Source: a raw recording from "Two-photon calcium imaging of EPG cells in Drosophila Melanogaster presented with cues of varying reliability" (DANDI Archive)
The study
The authors image EPG (head-direction, or compass) neurons in flies given visual and wind cues of varying reliability, to ask how cue reliability shapes the head-direction signal and how cues are combined and learned.

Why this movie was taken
It is one of many recordings, not chosen for what it shows. A head-fixed adult female Drosophila (fly 30, 60D05/GCaMP7f) walks on an air-supported ball while a bright stripe rotates around her in open loop, regardless of her turns; stripe speed, direction and position are not in the file. Two-photon imaging covers the protocerebral bridge, running across the frame; each half maps the full circle of directions. GCaMP7f brightens with calcium. Top: fluorescence, mean of 12 planes. Bottom: rise above each pixel's 20th percentile in the clip; leftover brain movement also shows there. 138 frames, 0 to 29.88 s, two volumes averaged per frame (about 0.22 s). Ball heading is listed every 1 s to 27 s: about -313 degrees cumulative by 13 s, then back-and-forth turns, ending at -326. Rigid in-plane motion correction, smoothing and fixed contrast; depth is lost by averaging; scale not recorded; view may be mirrored.

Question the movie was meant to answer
How does EPG activity along the bridge behave over time while the stripe rotates independently of the fly's turns?

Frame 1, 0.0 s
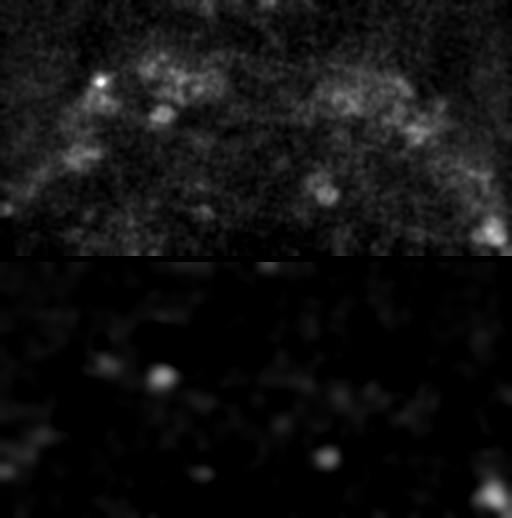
The EPG neurons are the fly's compass cells. Each takes input in one wedge of the ellipsoid body and sends an axon to a bridge glomerulus, so neighbouring glomeruli represent neighbouring headings, and the circle is mapped once in each half. In other work, recurrent excitation and broad inhibition, partly through Δ7 neurons, sustain one activity bump per half. PEN neurons push both bumps along as the fly turns, while visual ring neurons tie them to landmarks. Here the stripe ignores her turns, so the two signals can disagree, testing whether the bump follows the stripe, self-motion or a compromise.

GCaMP7f outlines the bridge as a dim, patchy arch, weak near the midline, and no glomerulus rises clearly above its baseline. The compass cannot be read yet. The signals that do rise lie off the arch: a patch beyond one lateral end and compact spots below it, probably EPG cell bodies or neurite bundles. Bright spots off the bridge and a dim bridge together suggest that this first frame sits at a slightly different depth. Another recording from the same fly begins with the same spots, so a start-of-scan shift is likelier than calcium. One frame gives no direction of travel.

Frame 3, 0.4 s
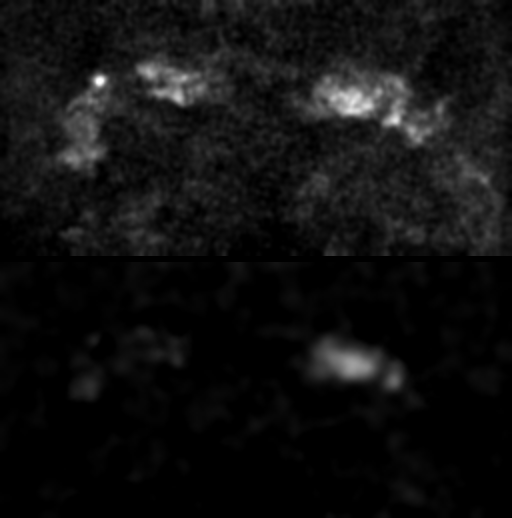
An EPG bump is now clear in one half of the bridge. GCaMP7f rises in its inner-to-middle glomeruli by 0.2 s, and by 0.4 s the rise is stronger, its peak lies slightly farther from the midline, and a neighbouring lateral patch has joined. Recurrent excitation probably recruits these adjacent compass cells as the represented heading shifts, but strengthening in place could look similar.

In the other half, a weak rise sits in more lateral glomeruli, with faint signal appearing closer to the midline by 0.4 s. This is tentatively the partner bump: the two maps run in the same direction along the bridge, so an outward shift in one half should accompany an inward shift in the other. Stripe and self-motion cannot be separated in so short an interval.

The spots below the arch and beyond its end vanish together within 0.2 s as the bridge brightens, which fits a change of imaging depth rather than calcium decay in those cells.

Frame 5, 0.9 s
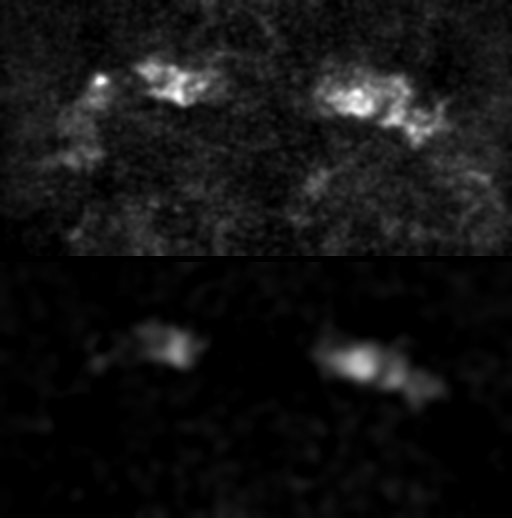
The compass now shows a matched pair of EPG bumps, and both are moving the same way along the bridge. In the half with the stronger bump, GCaMP7f fades at the inner edge and the peak creeps outward. The next patch rises by 0.7 s and a still more lateral one by 0.9 s, just as the peak itself dims slightly. In the other half, the lateral rise seen at 0.4 s is lost while glomeruli nearer the midline climb steadily.

Gain ahead and loss behind in both halves makes strengthening in place less likely and supports the tentative partner bump: the represented heading is rotating. Recurrent excitation probably recruits the leading EPG cells while inhibition silences the trailing ones, with the sensor's slow decay stretching the trailing edge. The main peak moves much less than the leading edge, so part of the change is broadening. The ball records only about 3 degrees of turning over the first second, so PEN drive from a turn is a poor explanation for a shift across glomeruli that each span roughly 45 degrees. Ring-neuron input from the moving stripe is likelier, although stripe position is unrecorded.

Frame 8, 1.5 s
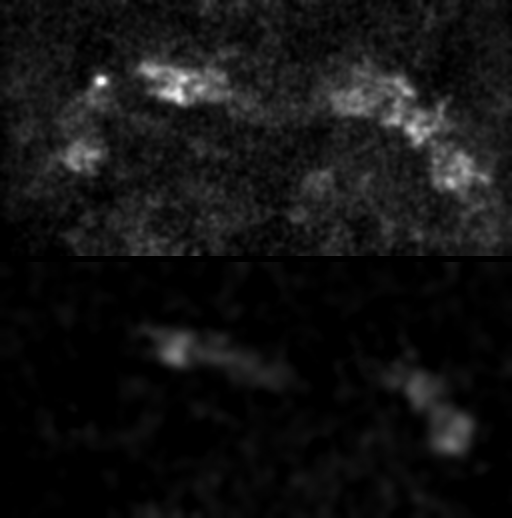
The compass heading keeps rotating in the same direction, and now the EPG peak itself moves, not just its leading edge. In the half with the stronger bump, calcium evens out across three neighbouring patches by 1.3 s. By 1.5 s the inner two have nearly lost their rise, and a new, more lateral patch is strongest. The partner bump keeps its peak but extends a faint tail toward the midline, as matched maps predict.

Leading EPG cells are probably being recruited while inhibition silences those behind. Both bumps are dimmer and more spread out, consistent with calcium shared among more cells during a fast shift.

The last step is abrupt, but cell bodies below the arch hold steady across it, so brain movement in depth is unlikely to have produced it. The opposite lateral end brightens in fluorescence while still below its own baseline, and may be recovering from inhibition. The fly has turned no more than about 6 degrees since the start, so a burst of turning is a poor explanation and the moving stripe is the likelier driver.

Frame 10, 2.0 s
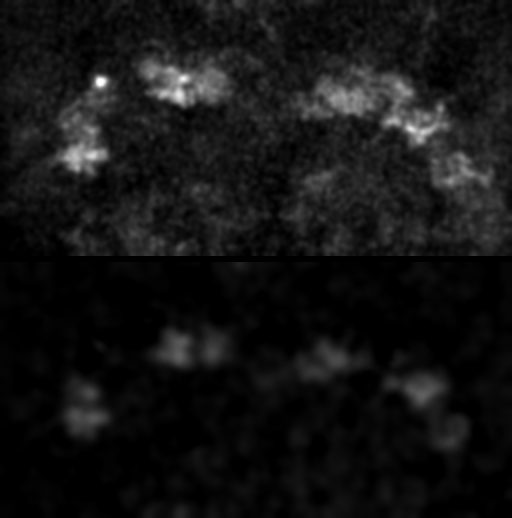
The EPG bumps appear to be reaching the end of the heading map and wrapping around to its start. By 1.7 s both outer glomeruli in one half are strengthening, and the partner bump has spread from the middle of its half almost to the midline. By 2.0 s those leading-end signals have faded. New rises now sit at the opposite end of each map, near the midline in the first half and at the lateral tip in the second, where the rise first appeared at 1.7 s. Because the map is circular, these are neighbouring headings, so matched entry in both halves fits continued rotation in the same direction.

The wrap is not clean. The partner's middle glomeruli stay active while its tip lights, and in the first half the outermost patch fades before the one behind it, which slow sensor decay alone would not explain. Each half may briefly hold two weak, competing peaks, as if a new bump forms at the stripe's heading before the old one is suppressed. The fly has turned only about 6 degrees by now, so turning adds little of its own. Cell bodies below the arch stay steady, which argues against brain movement in depth.

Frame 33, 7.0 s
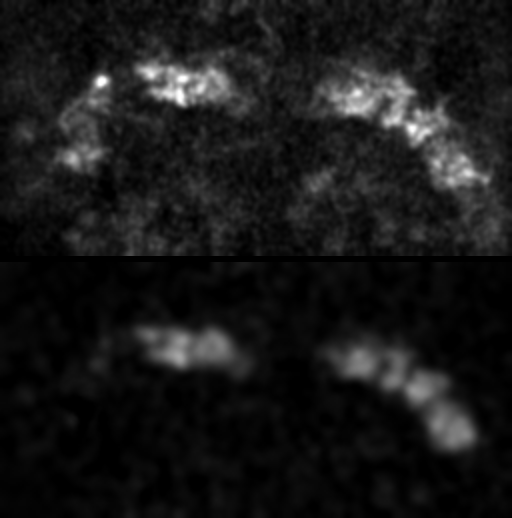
The compass heading has become a repeating rotation: the paired EPG bumps go once around the map in about 2 s, in the same direction as before. GCaMP7f collects in one half's lateral tip while the partner slides toward the midline and reappears at its own lateral end. By 6.1 s the first bump is bright beside the midline. Both then sweep along, and by 7.0 s the broad pattern of 5.0 s has returned.

The wrap near 5.7 s is cleaner than the one at 2.0 s: the partner clears its middle glomeruli, passes through the dim ones beside the midline and only then settles at its tip, so one peak per half travels round. The near-midline peak is also stronger than in the first turn. Some unevenness of pace remains, and calcium decay and frame averaging probably add to the spread.

The fly turned only about 170 degrees between 2 and 7 s, while the compass made more than two and a half turns. Ring-neuron input from the stripe is probably dominating self-motion, though stripe position is unrecorded.

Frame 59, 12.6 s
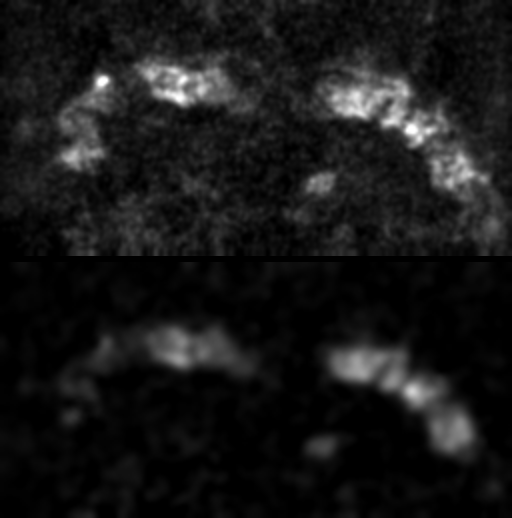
The EPG compass is still rotating in the same direction at about 2 s per turn, so its activity pattern has hardly changed since 7.0 s. The fly's average turning of roughly 24 degrees per second would need about 15 s per turn. The persistence therefore strengthens the case for stripe-driven ring-neuron input, although stripe position is unrecorded.

Calcium is concentrated at one half's lateral tip from 10.9 to 11.3 s, then beside the midline from 11.8 to 12.4 s. The heading does not pause there: the peak creeps outward within that bright patch while the partner's calcium moves from its lateral tip to its middle glomeruli. By 12.6 s the first bump has spread to the outer glomeruli. Recurrent excitation and inhibition probably keep the bump narrow, while lingering calcium smears its faster shift.

The partner half reaches its lateral tip by 11.3 s, about half a second before the first half is bright at the midline. The two halves are known to be offset by one wedge, 22.5 degrees [PMC9477501], but that would take only about 0.12 s at this pace. The bright patch therefore probably lies beyond the innermost glomerulus, whose own signal is dim.

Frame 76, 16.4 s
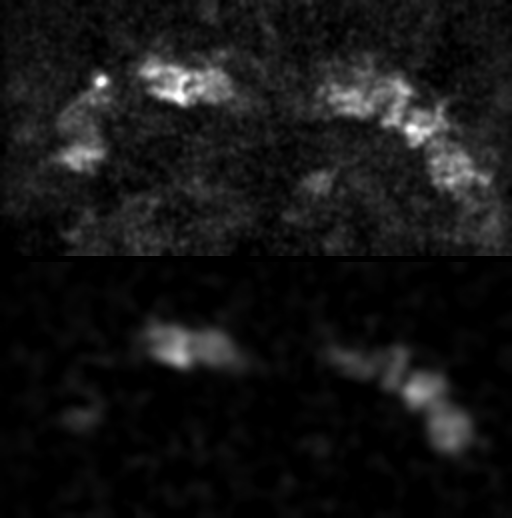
The EPG compass keeps its rhythm of just under 2 s per turn, even though the fly's net turning gave way to back-and-forth turns after 13 s, and she was turning the opposite way from about 14 to 17 s. If self-motion were steering the bump through PEN neurons, its drift should slow or reverse with her. Pulse timing does neither, and the bump still creeps outward in one half and inward in the other. This is the strongest support yet for stripe-driven ring-neuron input, although stripe position is unrecorded.

The wrap has become untidy. One half's two outer glomeruli stay lit from 14.6 to 15.3 s, and by 15.5 s activity appears beside the midline while the outer signal is still fading. The partner lights its lateral tip, but its middle glomeruli do not clear as they did in earlier turns; they brighten again from 15.0 to 15.3 s, and the glomeruli beside the midline rise less than usual. Lingering calcium cannot explain a renewed rise. A new peak probably forms while the old one persists, a handover rather than a smooth sweep.

The near-midline pulse is also about a third weaker than those before it. By 16.4 s the bump is mostly outer again.

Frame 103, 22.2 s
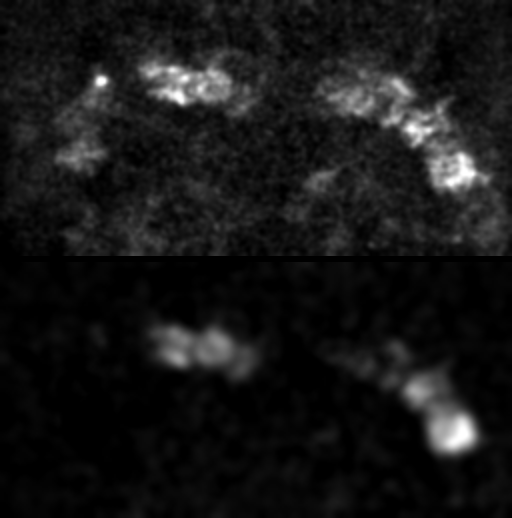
The EPG compass is still circling in the same direction, a little under 2 s per turn, and its near-midline pulse has recovered from the weak turn near 15.8 s. From 16 to 22 s the fly's heading ended only about 20 degrees from where it began, while the compass made about three turns, so her back-and-forth turns cannot add up to these rotations. Ring-neuron input from the stripe therefore remains the likelier driver. In other work these ring-to-EPG synapses are inhibitory and plastic [PMC12724720], but any relearning would be hard to see without stripe position.

The fast step is a sweep rather than a skip. In the half where the bump moves outward, calcium creeps across the patch beside the midline from 21.4 to 21.8 s. By 22.0 s the next, more lateral glomerulus has joined, and by 22.2 s the outermost is brightest while the inner ones fade. The intermediate glomeruli visibly rise, and one led at 20.3 s.

The wrap varies more than this sweep. It is clean near 17.2 s, but at 19.0 to 19.2 s and again near 21.0 s the partner's middle glomeruli stay lit while new peaks appear, so old and new peaks briefly overlap.

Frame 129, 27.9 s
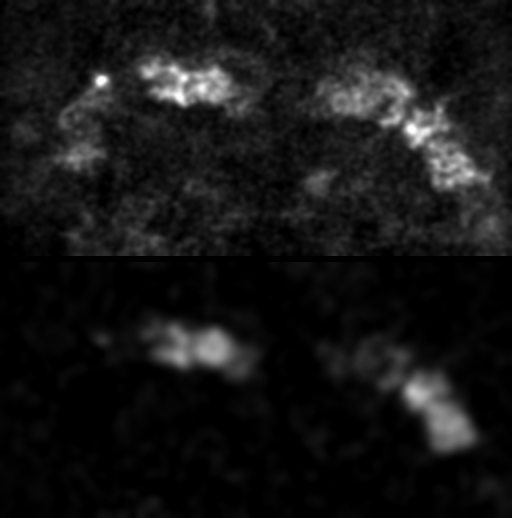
The EPG compass is still circling at a little under 2 s per turn, and the current pattern nearly matches that at 22.2 s after about three more turns. The near-midline pulse recurs in every cycle, weaker at 25.5 s and strong again at 27.3 s, so almost 28 s of activity has caused no lasting fatigue. This steadiness fits continued stripe-driven ring-neuron input, with stripe position still unrecorded.

The sweep away from the midline is steady. From 27.0 to 27.5 s, one half's peak creeps outward while the partner's activity shifts from the lateral glomeruli toward the middle ones, so the represented heading advances in both maps.

The wrap is where the bump falters. From 24.2 to 24.9 s, and again from 26.2 to 26.6 s, one half's two outer glomeruli stay lit while the partner's middle peak barely moves, and the partner's lateral tip lights without much activity in the glomeruli beside the midline. Within one or two frames the near-midline patch then takes over. The bump probably stalls and is handed to the new heading instead of travelling through it, perhaps because the network's own inertia cannot always keep up with the stripe.

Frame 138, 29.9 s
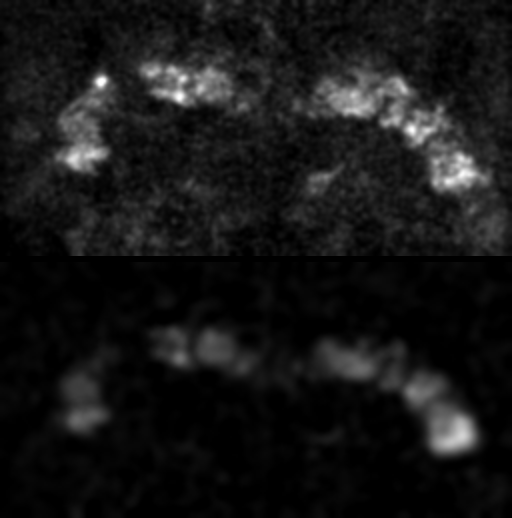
The EPG compass makes a last, less orderly turn. Calcium narrows onto one half's outer tip at 28.4 to 28.6 s while the partner bump nears the midline and starts to reappear at its own lateral tip. The first bump crosses to the midline by 28.8 s, as in earlier cycles.

The advance then falters. By 29.4 s the partner's middle glomeruli and the first half's next glomeruli have risen, but at 29.7 s both drop back while activity beside the midline strengthens again, a brief step backward in both maps. By 29.9 s the first half's outermost glomerulus is strongest. Cell bodies off the arch stay steady, so brain movement in depth is a poor explanation.

The partner's lateral tip also stays lit from 28.4 s to the end, about twice as long as in earlier turns. Sensor decay and averaging cannot account for that, because the tip cleared on time before. Each half probably holds an old and a new peak at once, as competition between stripe input and the network's persistent activity would produce. The outward order still holds overall. Ball heading is not listed after 27 s, so a turn by the fly could have contributed.

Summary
EPG neurons carry the fly's heading as one activity bump in each half of the bridge. From other work, recurrent excitation and broad inhibition sustain the bump, PEN neurons move it during turns, and inhibitory ring neurons tie it to visual landmarks.

Here the paired bumps advance in the same direction along the bridge by 0.9 s, wrap around the map at about 2.0 s and keep circling to the end. One site beside the midline shows 16 calcium pulses, one about every 1.9 s (roughly 190 degrees per second). The fly turned only about 6 degrees in the first 2 s, at about 24 degrees per second on average until 13 s, then back and forth. Pulse timing barely changes across that switch, about 1.90 s before and 1.92 s after, although adding her full turning rate should have altered it by roughly an eighth. The moving stripe, acting through ring neurons, is therefore the likely driver. The rhythm never stops, but some wraps are handovers between two peaks rather than smooth sweeps, pulse strength varies, and the bump steps back briefly at 29.7 s.

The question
The movie answers it partly. EPG activity forms matched bumps that circle the bridge in one overall direction for nearly 30 s. The shift is visible from 0.4 to 1.5 s, the wrap near 2.0 s, a complete cycle from 5.0 to 7.0 s, and the same pattern recurs at 22.2 and 27.9 s. The compass does not simply integrate her turns. Other recordings agree: in a second open-loop block the same fly's bumps circled the opposite way at about 11.6 s per turn, although her net turning had the same sign, and a closed-loop wind block showed no regular rotation. Pace and direction therefore change with the block, not with the animal.

Stripe position and speed are missing, so I cannot show that the bump follows the stripe, measure any lag, or exclude a small self-motion contribution. One recording also cannot test cue reliability or learning.

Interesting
1. The wrap is sometimes a jump. Most early turns pass through the dim glomeruli beside the midline, but near 2.0, 15.3, 19.1, 25.0 and 26.8 s these glomeruli rise only weakly, old peaks often persist and new ones appear elsewhere. The network may not always drag its bump as fast as the stripe moves. I am moderately sure of the pattern, not its cause. Test by stepping stripe speed and asking whether jumps replace sweeps above a limit.

2. Pulse strength varies while timing holds. Near-midline pulses are strong from about 4.5 to 14 s and weaker near 0.8, 15.8 and 25.5 s. Stronger pulses tend to accompany sustained turning in one direction, and the weak one at 15.8 s falls when she turns the other way. In other work bump size grows with turning speed [PMC12724720]. Cell-body brightness does not follow pulse strength closely, so brain movement is not the obvious cause, but with so few turns confidence is low. Test with a calcium-independent reference fluorophore, whole-bridge amplitude and ball speed across flies.

3. The halves wrap at different times, the partner's lateral tip leading the near-midline patch by about half a second. The known wedge offset of 22.5 degrees [PMC9477501] explains only about 0.12 s, so the bright patch probably lies beyond a dim innermost glomerulus. I am moderately sure. Test with glomerulus-resolved phase maps and rotation in both directions; an anatomical offset should persist, whereas a sensor lag should reverse.

